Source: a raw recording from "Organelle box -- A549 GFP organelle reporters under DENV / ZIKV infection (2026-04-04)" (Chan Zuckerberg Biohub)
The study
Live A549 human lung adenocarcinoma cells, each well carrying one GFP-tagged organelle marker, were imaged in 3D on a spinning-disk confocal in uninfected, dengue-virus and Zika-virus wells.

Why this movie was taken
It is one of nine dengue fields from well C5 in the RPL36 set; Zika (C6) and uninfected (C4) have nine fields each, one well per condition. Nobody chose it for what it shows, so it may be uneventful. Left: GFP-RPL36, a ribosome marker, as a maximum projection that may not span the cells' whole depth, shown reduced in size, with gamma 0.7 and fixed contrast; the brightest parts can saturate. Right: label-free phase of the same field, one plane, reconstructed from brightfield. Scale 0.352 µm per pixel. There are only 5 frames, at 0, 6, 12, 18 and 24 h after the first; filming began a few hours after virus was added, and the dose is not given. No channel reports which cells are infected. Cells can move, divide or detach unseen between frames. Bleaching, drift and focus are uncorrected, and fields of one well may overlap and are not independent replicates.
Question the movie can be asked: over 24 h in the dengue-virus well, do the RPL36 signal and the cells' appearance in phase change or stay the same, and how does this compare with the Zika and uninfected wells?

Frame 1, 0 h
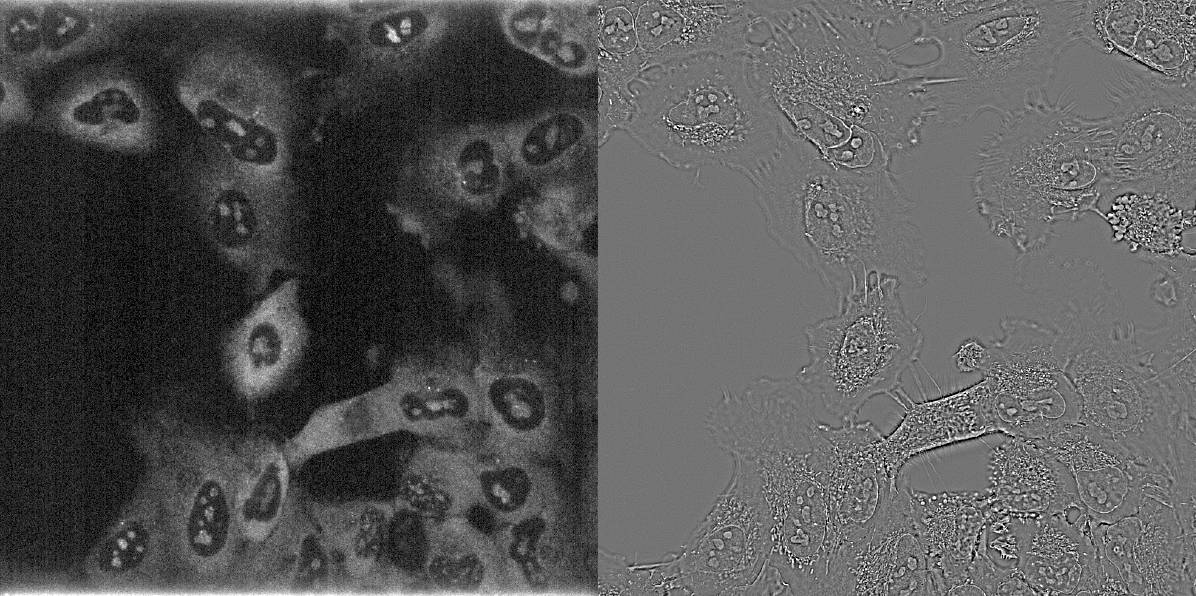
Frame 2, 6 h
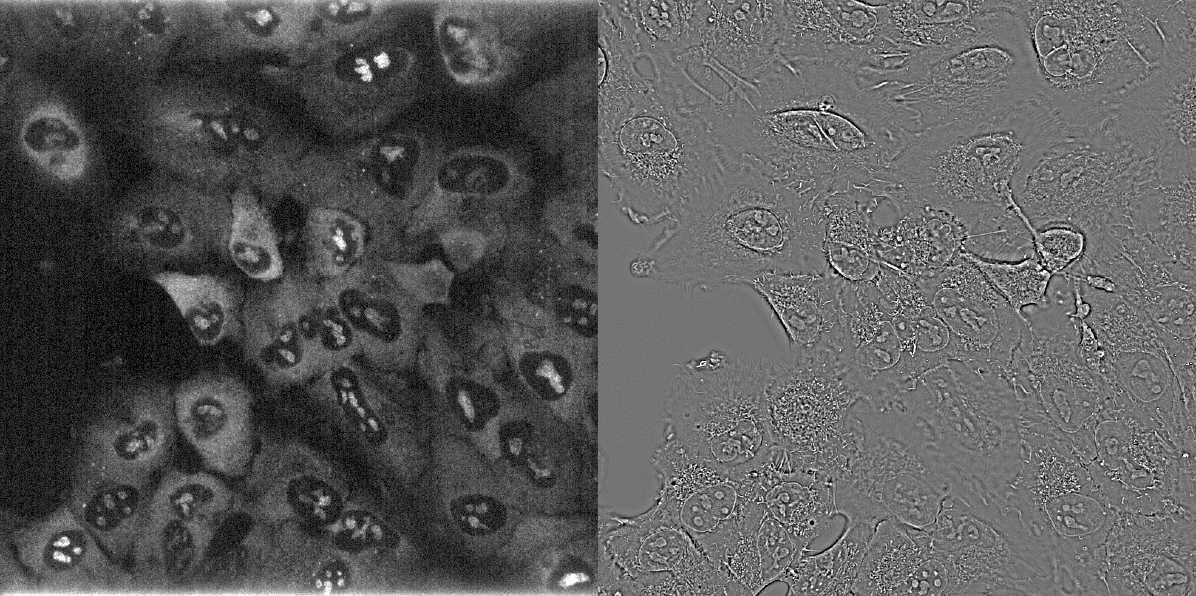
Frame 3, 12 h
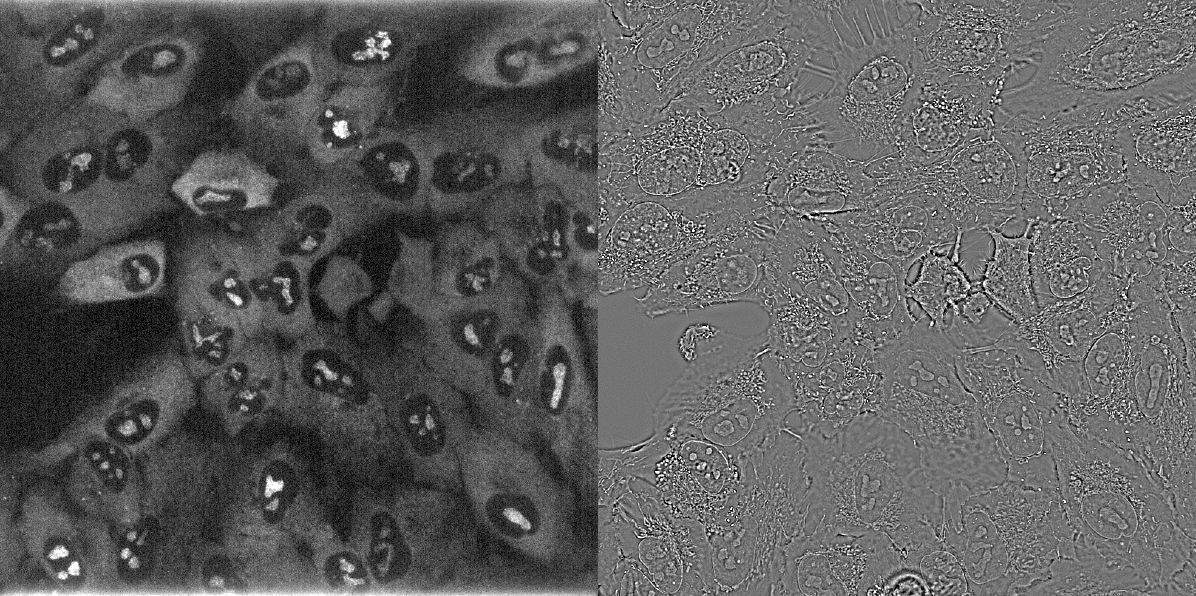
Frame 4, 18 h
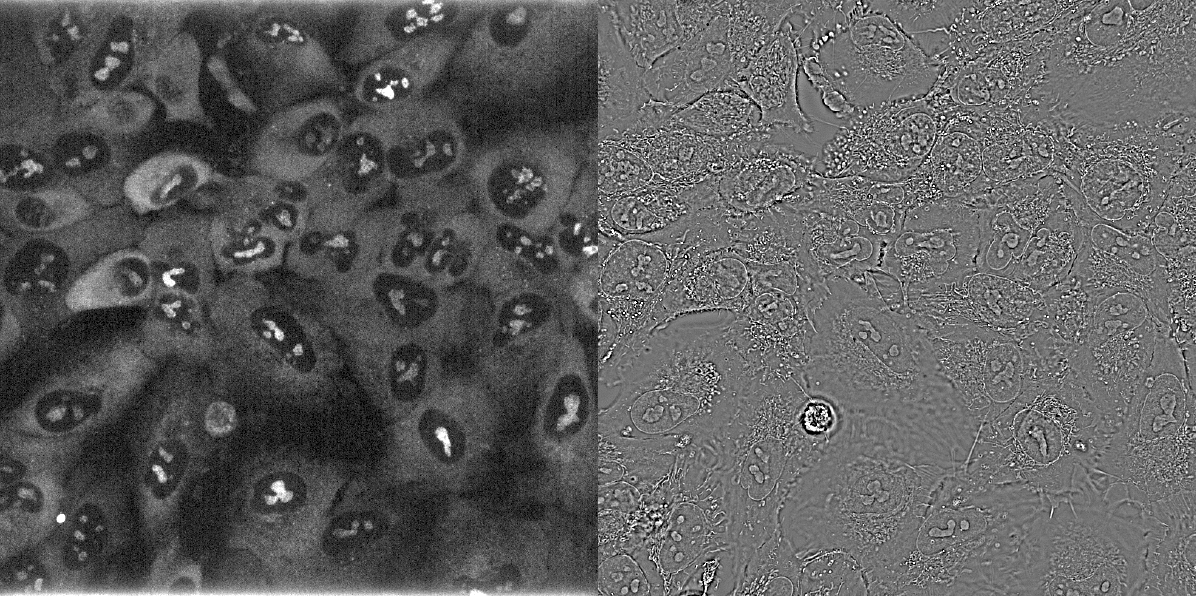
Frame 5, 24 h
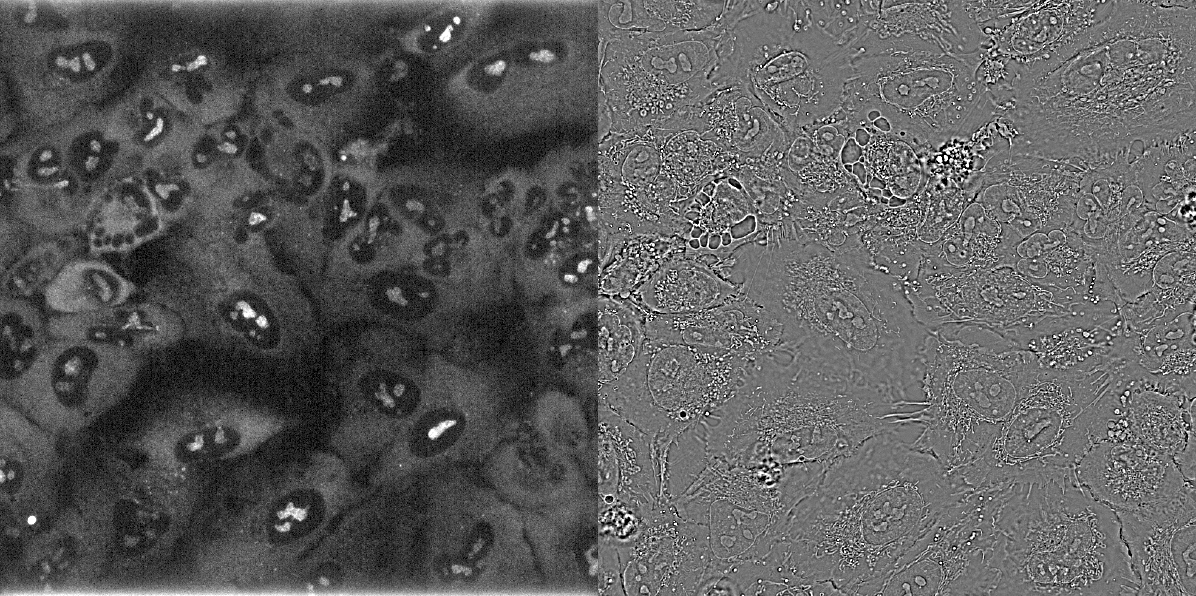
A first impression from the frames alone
Abrupt giant vacuolation in two cells, with ribosome-bearing cytoplasm squeezed into septa and a rim. At 24 h two cells hold many rounded compartments that exclude RPL36 and have sharp edges in phase. No cell at 18 h is obviously like this, so the change took at most about six hours in cells that stayed in view. In the first cell the compartments form a peripheral row around a central RPL36-rich mass, with bright septa between them. This suggests fluid-filled, membrane-bound compartments that displace cytoplasm rather than loss of ribosomes. The origin is unknown: swollen ER, macropinosomes and endolysosomes would all exclude RPL36. The peripheral arrangement slightly favours compartments derived from the cell surface in the first cell (guess). According to the notes, similar cells occur in other dengue and Zika fields but not in two uninfected fields.

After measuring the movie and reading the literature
Late giant fluid vacuoles in dengue-exposed lung cells
Five lung cells, in two of three fields examined from a dengue-virus well, held rings or clusters of clear compartments at 24 hours of filming; no such cell was seen in two uninfected fields, but whether the virus is the cause was not tested.

The tests that would settle cause and origin were not available: no viral antigen, membrane label, z-stack or blind count. What follows is a description of five cells in one dengue well.

At 24 h two cells in the main field carry partial rings of sharply walled compartments in phase, many matching dark holes in ribosome-tagged cytoplasm. Ten hand-placed examples are about 3-8 µm wide, with walls met on 21-24 of 24 directions. In the brighter cell, four clear vacuoles hold 8.7-9.8 units of signal against 36 in cytoplasm and 4.5 on bare ground; two others are 16 and 18. Contrast in the dimmer cell is weaker, and septa are only faintly visible.

The main threat is that retracting cells leave round border openings. These occur in uninfected and infected fields. In cell 1 a cytoplasmic rim separates the vacuole row from bare ground, and DENV_8 has three cells with foam beside the nucleus. Together these make enclosed vacuoles the best reading, and remove the reader's positional argument for a surface origin. Against this, a Zika-field cell shows a rim around lacunae that may be gaps, and one compartment in cell 2 is nearly as dark as bare ground. Automatic measurement did not show RPL36 exclusion in DENV_8; there it rests on the eye.

No comparable cell was seen at 6-18 h in the main field or at 12-18 h in DENV_8. The field-level appearance is thus late, but cells were not tracked.

In all, 2 of 3 dengue fields, 0 of 1 Zika fields and 0 of 2 uninfected fields show it clearly. With one well per condition and such small numbers this does not establish an infection link. The cluster detector gives 13 in DENV_8 and at most 1 in uninfected frames, but only 2 in the main case, so it cannot prove absence. Phase is a single plane, so projection did not create the walls; the GFP projection hides depth.

The nearest paper opened, a review, describes ER-derived vacuoles and paraptosis-like death with Zika; related papers report Zika in neural progenitors and myoblasts, dengue-exposed monocytes and drug-treated A549. Ten limited searches found no report of dengue in A549. This is probably a new case of a known kind, with the ribosome marker unable to tell ER from endolysosome or macropinosome. The archive's NCLN and LAMP1 wells at 18-24 h, with blind counts of all fields, are the next test; viral antigen staining would be needed for cause.

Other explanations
1. Gaps between retracting cells: they occur (main 12 h, ZIKV_0 24 h, uninfected_8 24 h). Against, for the scored cells: rim against bare ground in cell 1, perinuclear foam in DENV_8. For: a ZIKV_0 cell at 24 h shows a GFP-bright outer rim around peripheral lacunae with ragged phase walls, so a rim alone is not decisive; and one cell 2 vacuole (5.2-5.6) is almost as dark as bare ground (4.5), which a through-hole would also give. Gaps or through-holes for all five cells: about 5%; for some outer compartments of cell 2, not excluded.
2. Virus-independent vacuolation (crowding, nutrients, light, well or position effect): about 40%. Final density was not matched between fields.
3. Loss of ribosomes without compartments: contradicted by the phase walls; <2%.
4. Cell-surface origin from peripheral position: position does not support it, since DENV_8 foam is perinuclear; the origin itself is untested.
5. Lipid droplets: unlikely for the large ones, whose filtered-phase interiors (108.9-123.2) are close to bare ground (115.9), unlike expected bright lipid (inference). This phase is not quantitative and the small DENV_8 compartments were not tested.
6. Entosis: would be one vacuole around an inner cell (inference).

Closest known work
Nearest opened: PMC6971992 (passages), a review: extensive ER-derived vacuoles and paraptosis-like death in Zika-infected cells by time-lapse and EM. Same: late cytoplasmic vacuoles with a flavivirus. Differs: Zika; the passages read do not show dengue or A549.
PMC9555206 (passages opened): Zika-infected neural progenitors, 217 of 247 (88%) vacuole-positive; differs in virus, cell and frequency.
PMC7508361 (passages opened): Zika, human myoblasts, strong vacuolization at 48 h.
PMC8121593 (passages opened): dengue exposure, vacuolated blood mononuclear cells 82.5% vs 24.1% mock at 24 h; same virus, different cell, TNF-associated.
PMC9267113 (passages opened): drug-induced methuosis in A549; same cell line, no virus.
PMC5470047 (Monel 2017): the primary Zika report, tried but not in the open collection; known only through citing papers.
What is left as new: the same kind of vacuole in A549 from a dengue well, with a ribosome marker and an 18-24 h window; five cells, cause untested.

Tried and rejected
Closed-wall detector: 1 hit in the main movie at 24 h, but also 1 each in DENV_4 18 h, ZIKV_0 24 h and uninfected_8 0 h; failed as a test. Ring score: hundreds of hits per frame in every movie, led by debris and granules; unusable.
Cluster detector: largest cluster 13 in DENV_8 at 24 h and 1 or fewer in all 10 uninfected frames; but 2 in the main movie's visible case, equal to DENV_4 at 12 h and ZIKV_0 at 24 h. It separates DENV_8 and cannot prove absence elsewhere.
Automatic GFP inside/around in DENV_8: medians 20.2/19.7, 16.2/15.6, 16.2/14.0, with only 11 of 31, 17 of 41 and 1 of 12 objects darker than surroundings. So RPL36 exclusion is not shown by measurement there; dark holes are seen by eye in two of the three cells. Small size, blur and projection may hide it (inference).
Fields compared by phase correlation: no shift-only overlap of main with DENV_8, DENV_4 or ZIKV_0 (peaks about 5; self-shift control 292); not a full exclusion.
Inspection was unblinded. At full size: main 6-24 h, uninfected 6-24 h, DENV_8 12-24 h, DENV_4 and ZIKV_0 18-24 h. Other frames were reduced-size only; DENV_8 0-6 h was seen only by the detector.

